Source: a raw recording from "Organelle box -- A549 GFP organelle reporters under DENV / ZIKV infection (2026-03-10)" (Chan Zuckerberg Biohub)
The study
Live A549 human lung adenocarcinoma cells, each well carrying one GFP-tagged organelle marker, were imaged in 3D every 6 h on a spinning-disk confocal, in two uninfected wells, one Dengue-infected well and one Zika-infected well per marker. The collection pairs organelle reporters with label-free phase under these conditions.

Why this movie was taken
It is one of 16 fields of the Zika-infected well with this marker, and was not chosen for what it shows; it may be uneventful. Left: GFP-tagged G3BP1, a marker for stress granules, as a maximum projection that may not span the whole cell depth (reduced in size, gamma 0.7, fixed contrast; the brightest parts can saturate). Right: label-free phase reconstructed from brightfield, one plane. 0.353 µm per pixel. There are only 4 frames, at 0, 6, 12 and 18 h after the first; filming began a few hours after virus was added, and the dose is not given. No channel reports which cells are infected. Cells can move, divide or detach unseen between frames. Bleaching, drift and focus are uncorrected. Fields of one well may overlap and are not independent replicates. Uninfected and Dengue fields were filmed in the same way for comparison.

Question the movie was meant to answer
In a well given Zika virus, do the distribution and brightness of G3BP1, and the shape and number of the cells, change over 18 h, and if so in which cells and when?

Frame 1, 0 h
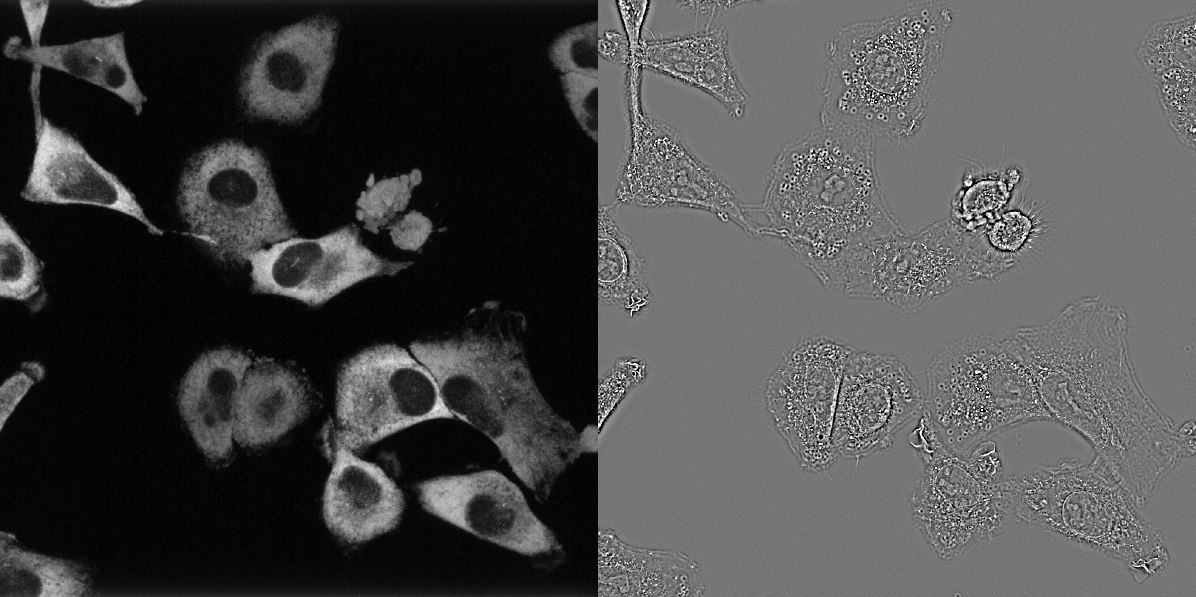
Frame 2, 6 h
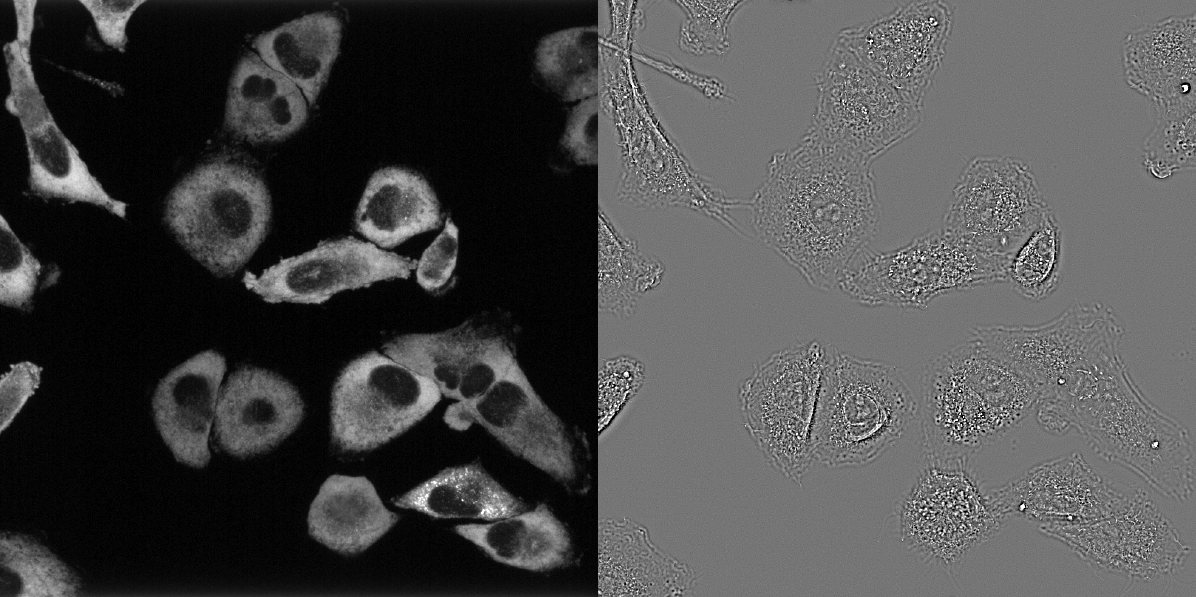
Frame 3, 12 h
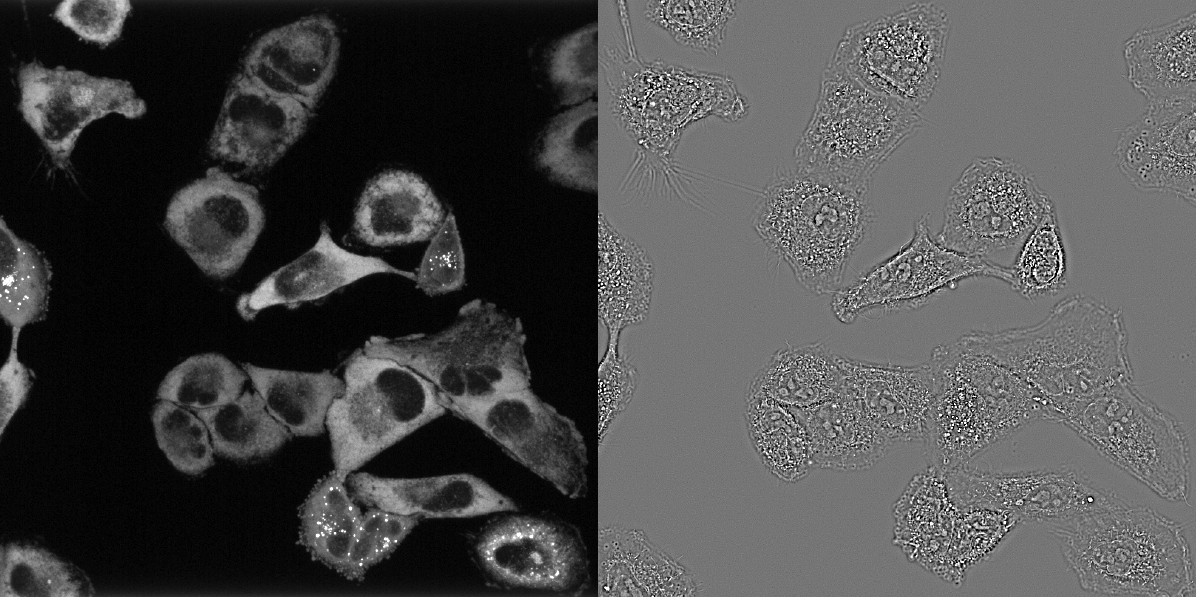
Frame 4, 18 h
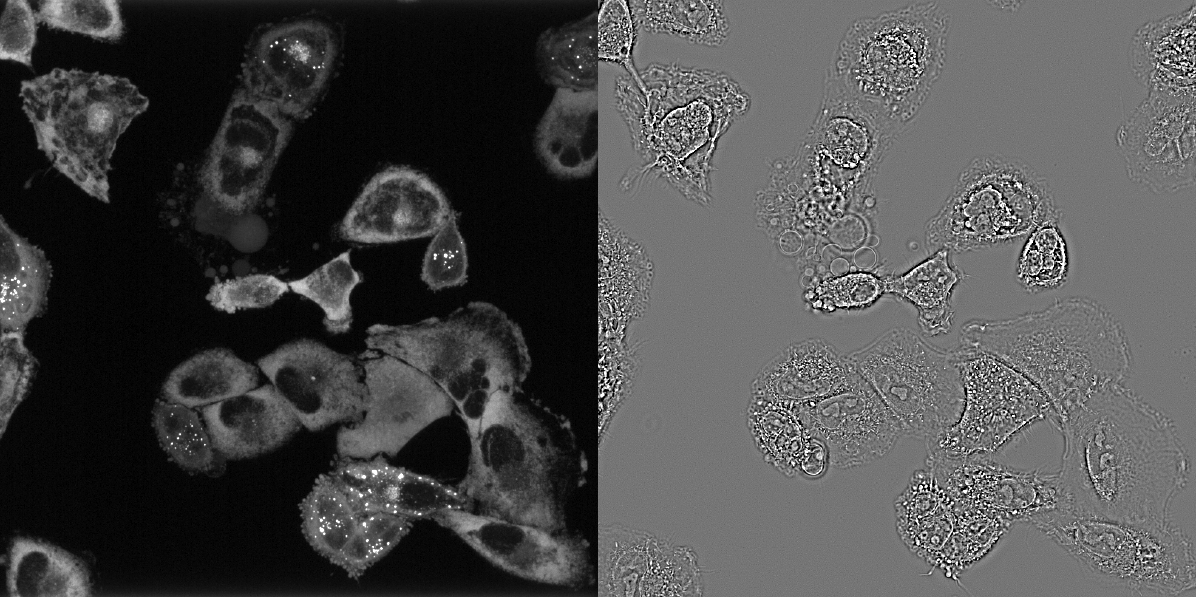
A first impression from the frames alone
Granules may switch off and on again in adjacent cells, out of phase. Frames: by position, the upper cell of this pair is granular at 6 h, diffuse at 12 h and granular at 18 h, while the lower-right position is diffuse, granular, then diffuse. Inference: if each cell kept its place, both dissolve and re-form granules over hours, in opposite phase. Known from other work: stress granules can oscillate in virus-infected cells (described for hepatitis C virus) through opposing eIF2α phosphorylation and dephosphorylation. The rival is that the two motile cells exchanged places, which the similar patch in the granular cell at 12 and 18 h favours. Either answer matters: one is cycling translational arrest, the other a granular state lasting 12 h in one cell.

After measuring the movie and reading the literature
Granules cycle or two cells trade places: undecided
In a dish given Zika virus, stress granules seem to jump back and forth between two touching lung cells every six hours, but with so few pictures we cannot tell whether the cells switch granules on and off or simply trade places.

Stress granules are protein-RNA droplets that form when a cell slows protein making. At lower right of this Zika-well field there is one cell at 0 h and a touching pair from 6 h. The upper is granular at 6 h, diffuse at 12 h and granular at 18 h; the lower is the reverse. The share of G3BP1 in puncta is 0.105, 0.020, 0.160 in the upper position and 0.029, 0.106, 0.016 in the lower, confirmed by a second measure. Focus and bleaching cannot easily explain this, because granular and diffuse cells touch in the same frame. The projection's limited depth could hide some granules but is unlikely to alternate between neighbours.

The needed test, following each cell between frames, cannot be run. If both stayed, each dissolved or formed granules in step with the other. If they exchanged places twice, one was granular throughout.

Evidence for staying: exchange needs steps of 31-54 µm, staying 2-13 µm. None of 35 automated links in this field, and 5 of 341 in six fields, exceeded 30 µm, though that linking cannot see exchanges. Cell polarity also favours staying. Evidence for exchange: hand-followed granular cells were still granular six hours later in 21 of 27 intervals (18 of 23 Zika, 3 of 4 Dengue), and none regained granules after losing them. But 6 of 27 fell below the cut, and one is a clear loss: a nearly stationary cell in another Zika field went from 0.103 to 0.008 between 12 and 18 h, when a smooth rounded body indented its nucleus. Total G3BP1 and nuclear area do not discriminate; nucleolar matching failed its control, and an automatic persistence test failed its uninfected control.

By eye, the one uninfected field opened had no cells with many bright granules, while the Zika and Dengue fields did. One control field does not establish a virus effect, and nothing shows which cells are infected.

Oscillating granules are described for hepatitis C, Newcastle disease and Sendai viruses, while flaviviruses are said to block assembly. Zika raises PKR-dependent eIF2α phosphorylation in A549 after 12 h. Granules can clear within 20 min to 3 h, so 6 h sampling can hide whole cycles. The record has no paper.

I put two exchanges at about 45%, cycling in both at 35%, a mixture at 12% and a newcomer at 7%. The switching pattern is shown in one pair; cycling is not. Imaging every 5-10 min with a nuclear label would decide.

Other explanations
(1) Both cells stayed and cycled out of phase, about 35%. For: shortest displacements (2-13 µm), polarity, losses in up to 6 of 27 intervals. Against: 0 regained granules; needs four transitions.
(2) One exchange plus one loss and one gain, about 12%. For: avoids a second exchange. Against: still needs a coincident loss and gain.
(3) A different granular cell entered from the bottom or right edge, about 7%. For: the 12 h granular cell lies near both edges. Against: two cells at every time from 6 h, so a matched departure is needed.
(4) Focus, projection depth, bleaching or saturation, about 1%: granular and diffuse cells coexist in every frame from 6 h.

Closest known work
Nearest opened: PMC7552005 (passages), a review stating that hepatitis C infection gives recurring stress-granule assembly and disassembly through PKR and GADD34, also seen with Newcastle disease and Sendai viruses, while flaviviruses block eIF2α phosphorylation and SG assembly. Same: the proposed phenomenon. Differs: virus, and here no tracking. Left as new if true: cycling in a Zika-exposed culture, in opposite phase in neighbours; that is not established.
PMC3873964 (Ruggieri 2012, primary report): not opened, not in the open collection; known through PMC7552005 and PMC4996823 (opened, passages).
PMC5531678 (opened, passages): Zika inhibits eIF2α-dependent granule assembly; cites HCV oscillation; passages returned report none for Zika.
PMC6613768 (opened, passages): 1-25% of otherwise untreated Zika-infected cells contain SGs, by immunofluorescence; no time tracking in the passages returned.
PMC10653888 (opened, passages): Zika and DENV4 in A549 raise p-eIF2α through PKR, after 12 h and peaking at 24 h; no granule cycling in the passages returned.
PMC8976915 (opened, passages): paracrine granules clear within 20 min of stress removal, canonical ones within 3 h; so 6 h can hide a whole cycle.

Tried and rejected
First watershed merged neighbours and was replaced by hand polygons. Total G3BP1, nuclear area and dilute cytoplasm do not separate identities. Nucleolar matching failed its control. First displacement run returned nothing, redone. Wide-disk counts missed the field 11 loss by catching neighbours' granules (7 and 7); a tight disk found it. My earlier count of about 25 retained intervals rested on those wide disks and the eye; the tight re-measurement gives 21 of 27, and the exchange probability was lowered. The 6 below 0.10: the field 11 loss; a second field 11 cell (0.218 to 0.066); two intervals of one field 12 edge cell (0.097, 0.074, 0.055); a field 12 cell that may have rounded up (0.281 to 0.063); an ambiguous Dengue link (0.081 to 0.054). An unselected automatic persistence test failed: it found as many 'granular' loci in the uninfected field (6-10 per frame) as in some Zika fields, so it is not used. Whole-frame spot counts are likewise unspecific (uninfected 38-74).

